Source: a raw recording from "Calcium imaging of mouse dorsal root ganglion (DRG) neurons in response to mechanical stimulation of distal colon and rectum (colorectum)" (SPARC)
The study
The authors record DRG neurons while stimulating the attached colorectum mechanically (distension, mucosal shear) and chemically (acidic hypertonic solution, inflammatory soup), to characterise colorectal afferents and map them across thoracolumbar and lumbosacral ganglia.

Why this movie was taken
It is one of many recordings across ganglia, mice and stimuli, not chosen for what it shows. It films the T12 ganglion of mouse 20200414 (female, 17.5 weeks, zymosan group), live ex vivo and still connected to the colorectum. VGLUT2 sensory neurons express GCaMP6f (brighter when calcium rises); only a small share of a ganglion's neurons serve the colon. Judging from the file name, the stimulus is probably graded distension, in steps from 15 to 60 mmHg; onset times are not recorded. Top: widefield fluorescence, reduced in size. Bottom: same field, aligned, each spot's rise over its baseline relative to its surroundings (black none, white 4%), lightly smoothed in space and time. It hides changes shared by the whole field; focus shifts, movement or drifting debris can light it up, and rings or crescents during shifts are probably dust. 175 frames, 0 to 34.8 s, one kept in 12, so brief events can be missed. Scale not recorded; the record's pixel size and frame rate do not fit this file.

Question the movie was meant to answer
Does calcium change in any neurons of this ganglion during the recording, and if so, where and when?

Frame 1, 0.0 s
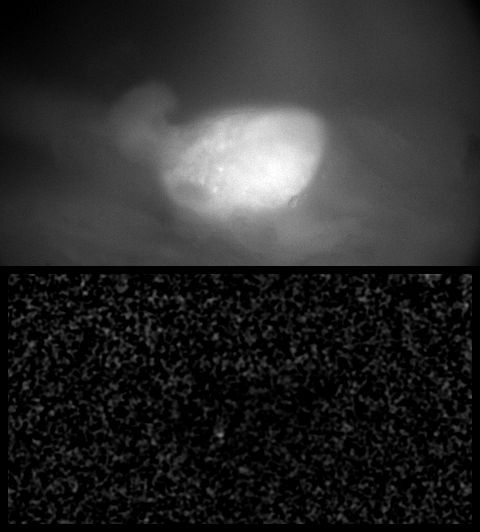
The T12 dorsal root ganglion holds the cell bodies of sensory neurons whose axons split, one branch running to peripheral tissue and the other to the spinal cord. A few of its neurons innervate the colorectum. When the gut wall stretches, mechanosensitive endings there depolarise and fire. Spikes that invade the soma open voltage-gated calcium channels, and GCaMP6f in the VGLUT2 neurons brightens, outlasting each spike by some hundreds of milliseconds. Graded distension, if that is the stimulus here, would ask which somata respond and at what pressure; high-threshold afferents should join only at noxious steps, and zymosan may have sensitised some.

The ganglion is now mostly at rest. Its compact body glows from pooled resting indicator and out-of-focus cells, with a few somata resolved on one flank, while the change map shows mainly noise. One small spot stands slightly above that noise and coincides with one of the brightest resolved somata. That neuron may hold slightly raised calcium, perhaps from ongoing or earlier firing, but a small shift of so bright a cell, or bleaching from a higher starting level, could look the same. Brightness alone does not show activity, since it also reflects indicator expression and depth.

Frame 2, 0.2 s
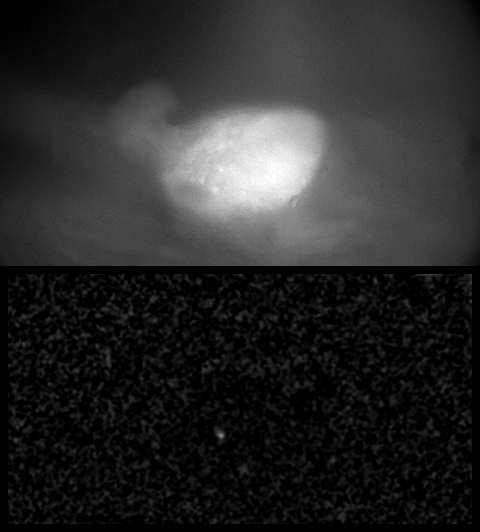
The same bright soma on the ganglion's flank remains the only candidate for raised calcium, and its neighbours stay at baseline. Its signal persists at the same place and is slightly stronger and more compact, so random noise is now an unlikely explanation. The speckle around it has faded, probably because the temporal smoothing has more frames to average here than at the recording's start, and that accounts for much of the spot's better contrast.

If the signal is calcium, this neuron was probably already firing, or recovering from firing, when recording began, since GCaMP6f and somatic calcium clearance would carry a burst's signal across 0.2 s. A slight displacement or bleaching of so bright a cell remains possible; a later decline followed by a fresh rise would favour firing. With one soma standing out, nothing yet suggests a recruited group of colorectal afferents.

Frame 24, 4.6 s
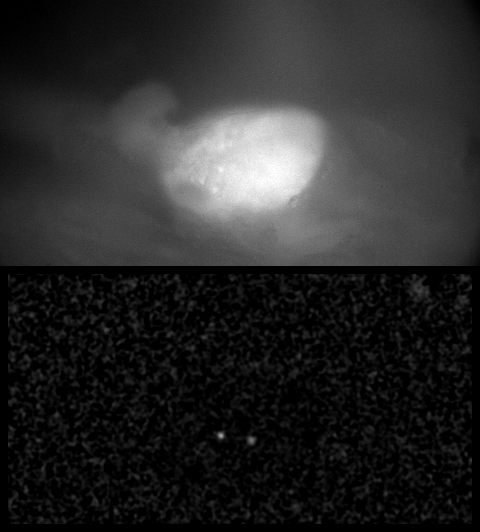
A second neuron has joined the first, and both now look like firing sensory neurons. The flank soma strengthened by 1.0 s, sank by 2.4 s and rose again by 3.2 s. Steady bleaching would not give that fresh rise, so repeated bursts with calcium clearance between them are now the better reading, although small movements of so bright a cell could still contribute.

The second neuron, deeper in the ganglion's glow where no soma is resolved, was silent at 2.4 s, bright by 3.2 s and fading by 4.6 s. A rise within 0.8 s and a slower fall fit spikes opening calcium channels in the soma, followed by pumping and buffering. Its compact signal, without a ring or crescent, argues against a focus shift.

The first cell's renewed rise falls in the same interval as the second's onset, so a shared stimulus such as a distension step is possible. But the first was active earlier, and independent ongoing firing would also fit. The other somata remain at baseline.

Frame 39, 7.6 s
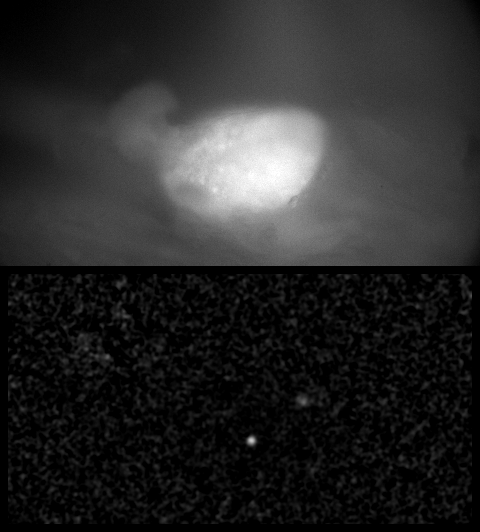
The second neuron has fired a separate new burst while the flank neuron is clearing its calcium, so the two are not locked together. The flank soma's signal fell steeply from 4.6 to 5.6 s and left the change map by about 6.4 s. In the fluorescence image the cell is still dimming at 7.6 s, while its bright neighbours hold steady to within about 1%, so this is slow calcium clearance in one cell, not a loss of focus. The second neuron had lost most of its calcium by 6.2 s, began rising again by 6.6 s, steeply from 7.0 s, and is now brighter than at 4.6 s. The near-return to baseline between rises suggests that spiking paused long enough for pumps and buffers to remove most of the load.

A weaker, broader signal near the ganglion's far margin began at about 4.8 s and has held its place since. It could be a deeper, out-of-focus neuron; faint patches outside the ganglion flicker on their own, faster time course and are not somata.

Such unmatched timing fits independent ongoing firing better than one sustained distension response, although differently adapting afferents could also diverge.

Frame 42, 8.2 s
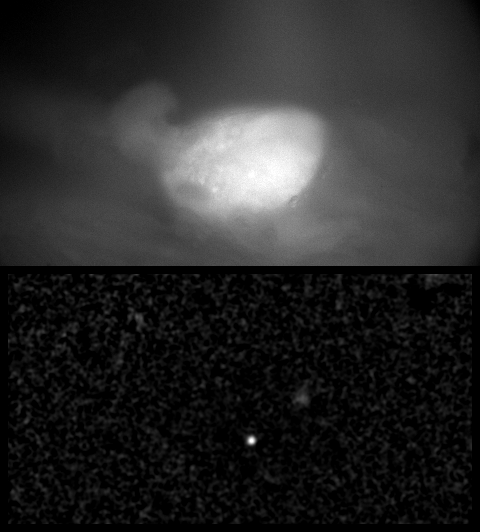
The second neuron is still loading calcium, so it has probably kept firing rather than given one brief burst. Its signal has climbed steadily since 7.6 s, and its steep rise now spans a little over 1 s. After a single short burst, pumps and buffers would probably have begun to lower the signal by now, although temporal smoothing stretches the rise somewhat. The soma itself now stands out as a small bright point in the fluorescence image, about 4 to 5% above its resting level, which makes a real neuron very likely; its position has not shifted.

The flank neuron has now dimmed close to the lowest level it has shown, about 6% below its early peak. The other resolved somata are unchanged, so this is sustained activity in one cell, without visible recruitment of a group. A distension-driven afferent or a spontaneously active one could both do this.

The broad signal near the far margin persists at about the strength it had at 7.6 s. A slow, blurred rise that stays in place fits a deep, out-of-focus neuron, but it does not yet show the clear rise and fall that would prove firing.

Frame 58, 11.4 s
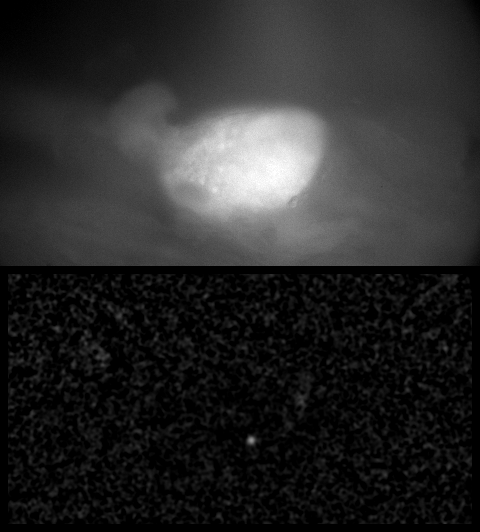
The second neuron has passed its peak and is now clearing calcium, after a response that outlasted its first. Its calcium was highest from about 8.2 to 9.0 s, declined only slowly to 10.8 s, and fell faster to a modest remainder by 11.4 s; the soma has sunk back toward the ganglion's glow. The fluorescence image shows the same near-plateau and slow decline, so the map's 4% ceiling does not create it. Firing was therefore probably sustained for one to two seconds and then slowed, letting pumps, mitochondria and buffers gain on a large calcium load.

The flank neuron reached its lowest level between about 8 and 10.6 s and has since edged up by 1 to 2% in the fluorescence image, too little to show in the map. No other soma has joined, so there is still no sign of group recruitment. The second neuron's fading could reflect an adapting afferent under held distension or the end of a spontaneous bout.

The broad signal near the far margin dipped near 9.4 s, partly returned by 10 to 11 s and is weakening again. It has stayed in place through these changes, so a deep, defocused neuron remains possible, though its ragged outline keeps a focus effect open.

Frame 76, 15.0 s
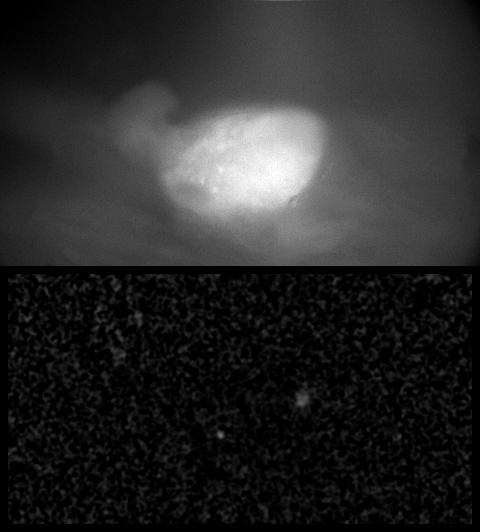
The second neuron has almost finished clearing its calcium, and the first neuron on the resolved flank has started a new rise. The second neuron's signal fell steadily from 12.0 s and was close to noise by 13.4 s, with a faint tail to about 14.4 s, so its firing has probably stopped or become too sparse to keep calcium raised. The flank soma, at the same place as before, brightened faintly from about 14.4 s and became a compact signal by 15.0 s, matched by a distinct bright point in the fluorescence image. About 8 s separate its bouts in the map, again out of step with the second neuron; in the fluorescence image it had been creeping up from its low since about 11 s, so sparse firing may have come before this bout.

The broad signal near the far margin vanished at about 13 s, returned by 14.4 s and is now stronger and rounder. This second rise at the same place, unlike the quick flicker of the patches outside the ganglion, strengthens the case for a deep, defocused neuron. A still weaker signal near the lower margin since about 13.8 s barely exceeds noise. Near-simultaneous onset at the flank and far sites could reflect a shared stimulus, but two candidates are weak evidence for recruitment.

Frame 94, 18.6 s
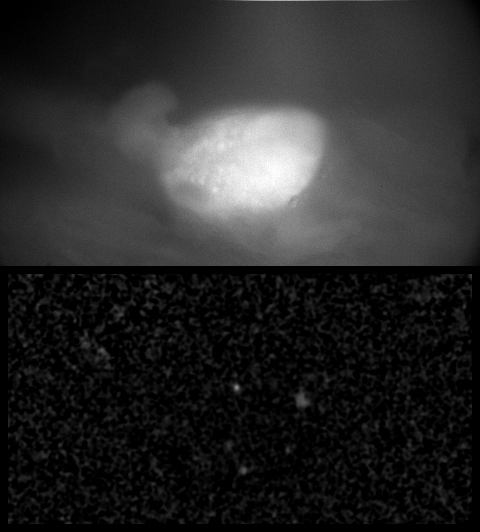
Activity in the ganglion is passing from one neuron to others, and this is the strongest hint so far of recruitment. The flank soma held its calcium through 16.6 s, then fell to baseline in the map by 18.0 s. Its calcium was raised for about 3 s, so it probably fired repeatedly before pumps and buffers cleared the load.

Meanwhile two compact signals arose near opposite margins of the ganglion, the lower one at about 17.2 s and the upper one at 17.4 to 17.6 s, and the upper is now the brighter. Both are probably somata beginning to spike, and both lie several cell widths from the second neuron, so neither is that cell returning. Their near-simultaneous onsets during the flank neuron's decline could reflect different thresholds during a pressure step or unrelated ongoing firing. A fainter spot beside the flank soma has been just above noise since about 16.4 s and is growing slowly, which may be another soma starting to fire.

The broad signal near the far margin peaked at about 17.4 s after more than 3 s of steady rise and is now falling. It is about twice as wide as the compact somata and does not follow the patches outside the ganglion, as a deep, out-of-focus neuron would do.

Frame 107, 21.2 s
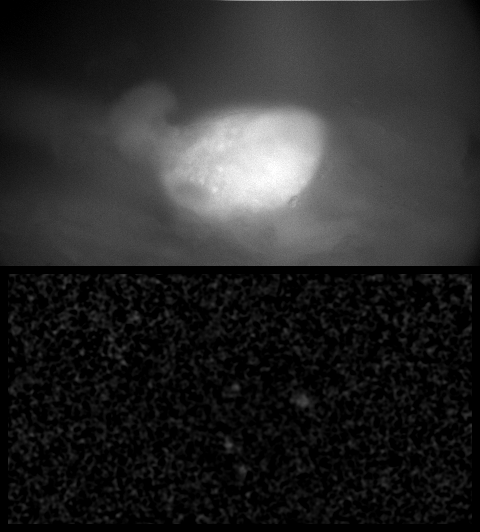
Activity in the ganglion is now spread over several weakly active sites with different time courses, but it is subsiding, not growing into a larger group. The upper-margin neuron stayed bright to about 20.2 s, then dimmed to about half by 21.2 s. Its signal has lasted almost 4 s, probably needing repeated spiking before pumps and buffers lowered its calcium. The lower-margin site peaked near 18.8 s, weakened by 20.0 s and has lingered at a lower level since.

The spot beside the flank neuron now deserves counting as a soma: it strengthened to 19.2 to 19.4 s, sank at 19.8 s, peaked near 20.8 s and is falling. Two bouts on top of a slow rise in one cell would explain this. It holds its position, the same rise appears in the fluorescence image, and the other flank somata have not sharpened, so a focus change is unlikely to be the cause.

The broad far-margin signal dipped near 19.7 s and partly recovered at about 20.4 s, so it does have some structure of its own, and a deep neuron is the likelier reading. These staggered changes weaken the case for one synchronous distension response, though afferents that adapt at different rates could still produce them.

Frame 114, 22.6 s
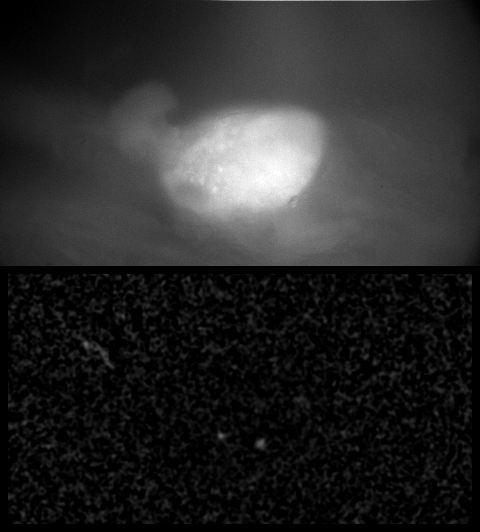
Firing has probably passed to the first neuron on the resolved flank and to a new neuron deep in the ganglion, while the earlier sites finish clearing their calcium. The two margin sites and the spot beside the flank neuron fell to near noise by about 22.2 s. The flank soma, at its usual place, began rising at about 21.2 s, was strongest at 22.2 to 22.4 s and is now weakening. Its quick rise and early decline fit a short burst, with pumps and buffers already lowering calcium.

The new compact signal, in the ganglion's glow, flickered weakly at 21.8 s, dropped at 22.2 s and is clear now. It is centred more than one cell width from the second neuron, which stays at baseline, so it is most likely a third, neighbouring soma. The staggered onsets again suggest independent firing or different thresholds more than one synchronous response.

The broad far-margin signal has been fading gradually since about 20.6 s, as slow clearance in a deep neuron would do. The thread-like signal outside the ganglion lies where earlier patches flickered and is not a soma.

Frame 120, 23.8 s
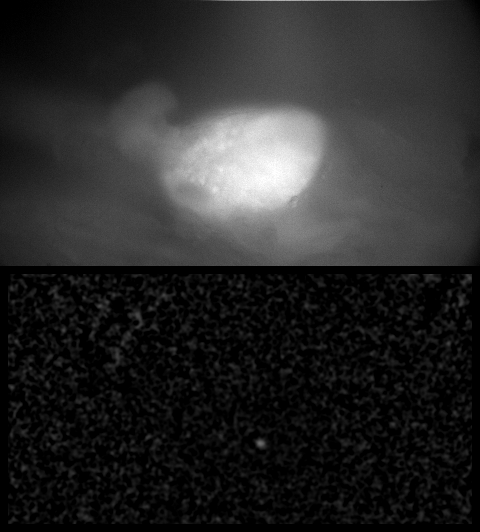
The third neuron, deep in the ganglion's glow, is the one soma with strongly raised calcium, and it too now seems to be clearing it. Its signal strengthened from 22.6 s to about 23.2 to 23.4 s, then weakened by about a third by 23.8 s. A rise of nearly 1 s suggests several spikes rather than one, with pumps and buffers overtaking calcium entry once firing slowed, though smoothing stretches the rise. The compact site did not move while its signal changed, and it never merged with the second neuron beside it, which stayed silent. Two adjacent somata can therefore fire separately.

The flank neuron's signal shrank through 23.0 s and was near noise by 23.6 s, while a bright neighbouring soma held steady. This selective loss supports calcium clearance in one cell over defocus. In the fluorescence image the flank neuron still sits above its lowest levels at 8 to 10 s and 20 s, so it may be firing sparsely between bouts. No other soma joined, so recruitment is still not evident. The patches outside the ganglion brightened along a different edge, as a slight sway of a fixed structure would cause.

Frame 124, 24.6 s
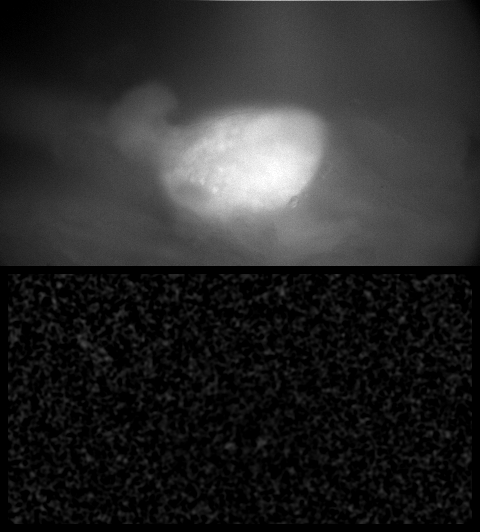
The third neuron has almost finished clearing its calcium, and the soma beside the flank neuron has fired again briefly. The third neuron's signal fell steadily from 23.8 s and is barely above noise by 24.6 s, so its firing has probably stopped or become too sparse to outpace pumps and buffers. This bout lasted roughly 2 to 2.5 s.

The other signal began at 24.0 s, was compact and strongest at 24.2 s, held at 24.4 s and is now fading. It lies exactly where the soma beside the flank neuron peaked at 20.8 s, and the fluorescence image brightens by about 2% at the same point, so a second short bout in that cell, probably a few spikes, is more likely than a tissue or focus shift. The flank neuron flickered weakly at 24.0 s too, but this is close to noise. The third neuron was already declining when the beside-flank soma rose, so these two give no evidence of shared recruitment. The ganglion is returning to near rest.

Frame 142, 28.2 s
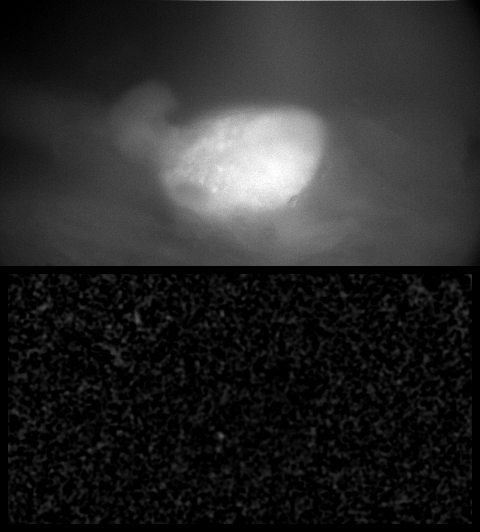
The first neuron on the resolved flank has fired another bout after about 2 to 3 s of quiet and is only partly cleared. Its signal was at its least at 25.2 to 25.4 s, rose from 25.8 s, passed through 26.4 s at moderate strength, peaked at 27.2 to 27.4 s and has been a weaker, level remainder since 28.0 s. A bright point at the same place in the fluorescence image supports a real cell, as does a compact signal that changes without moving. Calcium raised for more than 2 s suggests several spikes, with pumps and buffers gaining once firing slowed; the level remainder suggests that some firing continues.

The second and third neurons stayed near baseline after the third's tail faded, so the flank neuron again fired separately. A faint signal at the lower-margin site seen earlier rose at 26.0 s, held to about 27.0 s and faded by 28.2 s; its return to the same place makes a weakly active neuron there more plausible. The broad far-margin signal returned only weakly, at 24.6 to 27.2 s. Neither shows recruitment. Recurrent bouts in one cell fit ongoing firing, although repeated stimuli remain possible. The streaks outside the ganglion are the same flickering patches as before.

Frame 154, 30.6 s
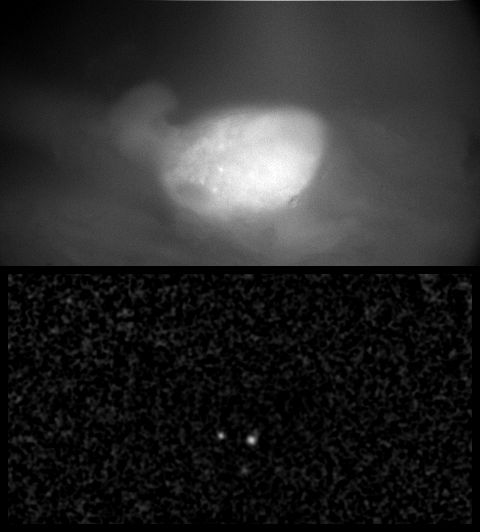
Two sensory neurons now hold raised calcium together, the clearest overlap since about 3 to 5 s. The flank soma's signal recovered from 28.4 s, strengthened to 29.4 s, dipped at 30.0 s and is high again now, with a sharp bright point in the fluorescence image. Fresh spikes are probably topping up its calcium before pumps and buffers can empty the cell.

The second neuron, at its own place in the glow and not at the third neuron's, was at baseline at 28.6 s, faint at 29.0 s and bright by 29.4 s. It peaked at 29.8 s, dipped by about a sixth at 30.2 to 30.4 s and is rising again. More than a second of raised calcium suggests continued firing, not one brief burst.

The two cells rose within about half a second of each other and then both dipped and recovered, the flank neuron leading slightly. This is the best sign yet of a shared drive, such as one stimulus acting on two afferents. However, a small tissue shift at 29.6 to 29.8 s could have contributed to the shared dip, and chance overlap of independent bouts remains possible. A faint signal has reappeared at the lower-margin site and is still weak.

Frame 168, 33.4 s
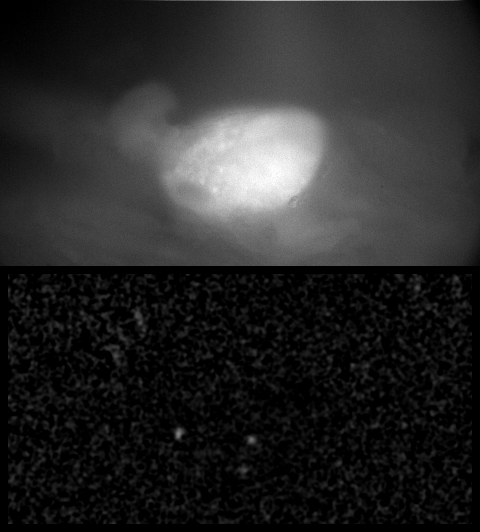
Both active neurons are now clearing calcium, though at different times, and the third neuron has fired a brief bout of its own. The second neuron peaked at 31.0 to 31.2 s, weakened gradually and is a modest remainder now, so its bout of more than 4 s probably needed repeated spiking before pumps and buffers gained. As it declined, the third neuron beside it brightened at 31.6 to 32.4 s and was near noise by 32.8 s, which fits a few spikes. The flank soma sagged at 31.2 s, recovered to a peak at 32.2 s, probably with more spikes, then fell to near noise by 33.2 s. These unmatched declines favour independent firing over one shared drive.

A new compact signal near the flank margin is clear now. It could be another soma starting to fire, but it was faint at 32.2 to 32.4 s, low at 32.8 s and is brightest now, in step with the patches outside the ganglion, so a small tissue or focus shift may contribute.

The lower-margin signal has stayed in place since about 30.4 s, at the site active at 17 to 21 s and 26 to 27 s. This recurrence makes a weakly active neuron there probable.

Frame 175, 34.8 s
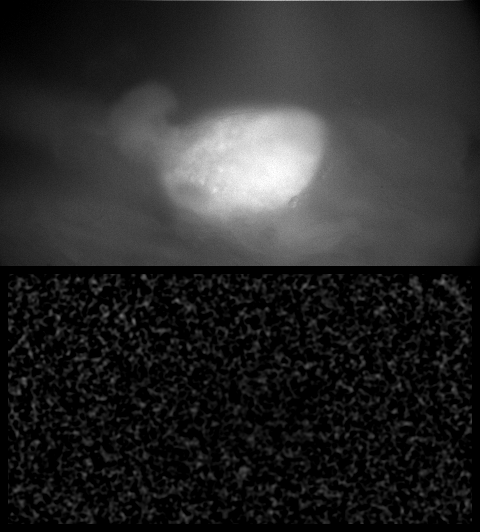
The ganglion ends the recording near rest, as the last active neurons clear their calcium. The second neuron's remainder shrank through 34.0 s and was close to noise by 34.4 s, completing a bout of about 5.5 s. The flank-margin signal weakened after 33.4 s and was lost by 34.2 s, which would fit a few spikes followed by pumping and buffering. It faded more slowly than the patches outside the ganglion and did not return with them at 34.4 s, although its two brightest moments had coincided with theirs, so a contribution from a tissue shift cannot be excluded.

The lower-margin signal strengthened from 33.8 to 34.6 s while the others vanished, making a weakly firing neuron more likely. Its final dimming is uncertain because noise rises at the recording's end.

Overall, at least five neurons probably fired: the flank neuron and the soma beside it, the second and third neurons deep in the glow, and the upper-margin neuron. Most bouts were unmatched in time. That favours ongoing activity over one synchronous distension response, but without stimulus times neither colorectal drive nor a zymosan effect can be established.

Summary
Sensory neurons in the ganglion carry signals from the periphery. Spikes that invade the soma open calcium channels, GCaMP6f brightens, and pumps and buffers then restore rest. In earlier work with this kind of preparation, GCaMP6f separated single spikes up to about 4 Hz (PMC6513768), so signals lasting seconds probably need repeated firing. Here most resolved somata stayed at baseline while at least five neurons probably fired.

A soma on the resolved flank was raised from 0 s and again near 3 s, left the map by 6.4 s, and returned at about 14 to 18 s, 21 to 23 s and 26 to 33 s, always at the same place. A second, deeper neuron fired at 2.5 to 6 s, most strongly at 6.5 to 13 s, and at 29 to 34 s. A third soma, just over one cell width from the second, fired at 22 to 25 s and briefly at 31.6 to 32.6 s. A soma beside the flank neuron fired at about 18 to 22 s and at 24 s, and an upper-margin neuron at 17.4 to 21.6 s. Weaker signals recurred at the lower margin, and a broad one near the far margin. The ganglion ended near rest.

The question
Yes, calcium very probably changes in several neurons, but the movie answers only partly. The strongest case is the second neuron at 8.2 s: its signal is compact and fixed, and the fluorescence itself rises by nearly 5%. The flank neuron is as convincing, since it varies by about 6% while bright neighbours stay within about 1%. The third, beside-flank and upper-margin neurons are smaller, at 2 to 3%, but compact and fixed. These three sites also brightened, at the same places, in two other recordings of this ganglion, one labelled mucosal shear and one probably distension. The lower-margin, flank-margin and broad far-margin sites are probable neurons but less certain. The far-margin signal is about twice as wide as the others, as a deep, out-of-focus soma would be. The patches outside the ganglion alternate about once a second at fixed places and are not cells. Without stimulus times, nothing shows that these cells serve the colon, and field-wide changes are hidden.

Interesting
Bouts lasted from under 1 s to about 7 s and recurred in the same cells. This could be intermittent ongoing firing, or responses to repeated stimuli. Scattered, staggered bouts also appear in the shear recording of this ganglion, and in a shear recording from a saline-group L1 ganglion. They therefore need neither distension nor zymosan, and I would not attribute them to inflammation from this movie. I am fairly sure of the recurrence but not of the cause. Longer unstimulated recordings, more untreated mice, and silencing the colorectal nerve would separate these.

The flank and second neurons were only partly out of step. Two of the second neuron's three rises, near 2.5 s and 28.7 s, came within about half a second of a renewed rise in the flank neuron, and both dipped near 30 s. But the second neuron's strongest bout, and the flank neuron's rises near 14, 21 and 26 s, had no partner. Chance, or two afferents with different thresholds under an occasional shared drive, could explain this. Confidence is low with so few rises. Synchronised pressure records over repeated steps, with retrograde labelling from the colorectum, would test it.

The flank neuron seldom returned to its lowest level. Between its later bouts, at 23 to 25 s, its fluorescence stayed well above the lows at 8 to 10 s and 19 to 20 s. Sparse firing between bouts is my guess; lidocaine on the nerve, which has been used to reveal the true calcium baseline of spontaneously active neurons (PMC11017743), would test it.

The soma beside the flank neuron began to brighten at about 16.4 s, while the flank neuron was still raised, and peaked at 20.8 s, after the flank neuron had quietened. Inflammation of the colon increases gap-junction coupling between satellite glia around different neurons (PMC4602093). But the slow, late peak, and the separate firing of the adjacent second and third neurons, argue against simple coupling here. Confidence is low. Gap-junction blockers and stimulation of single neurons, imaged at cellular resolution, could test it.

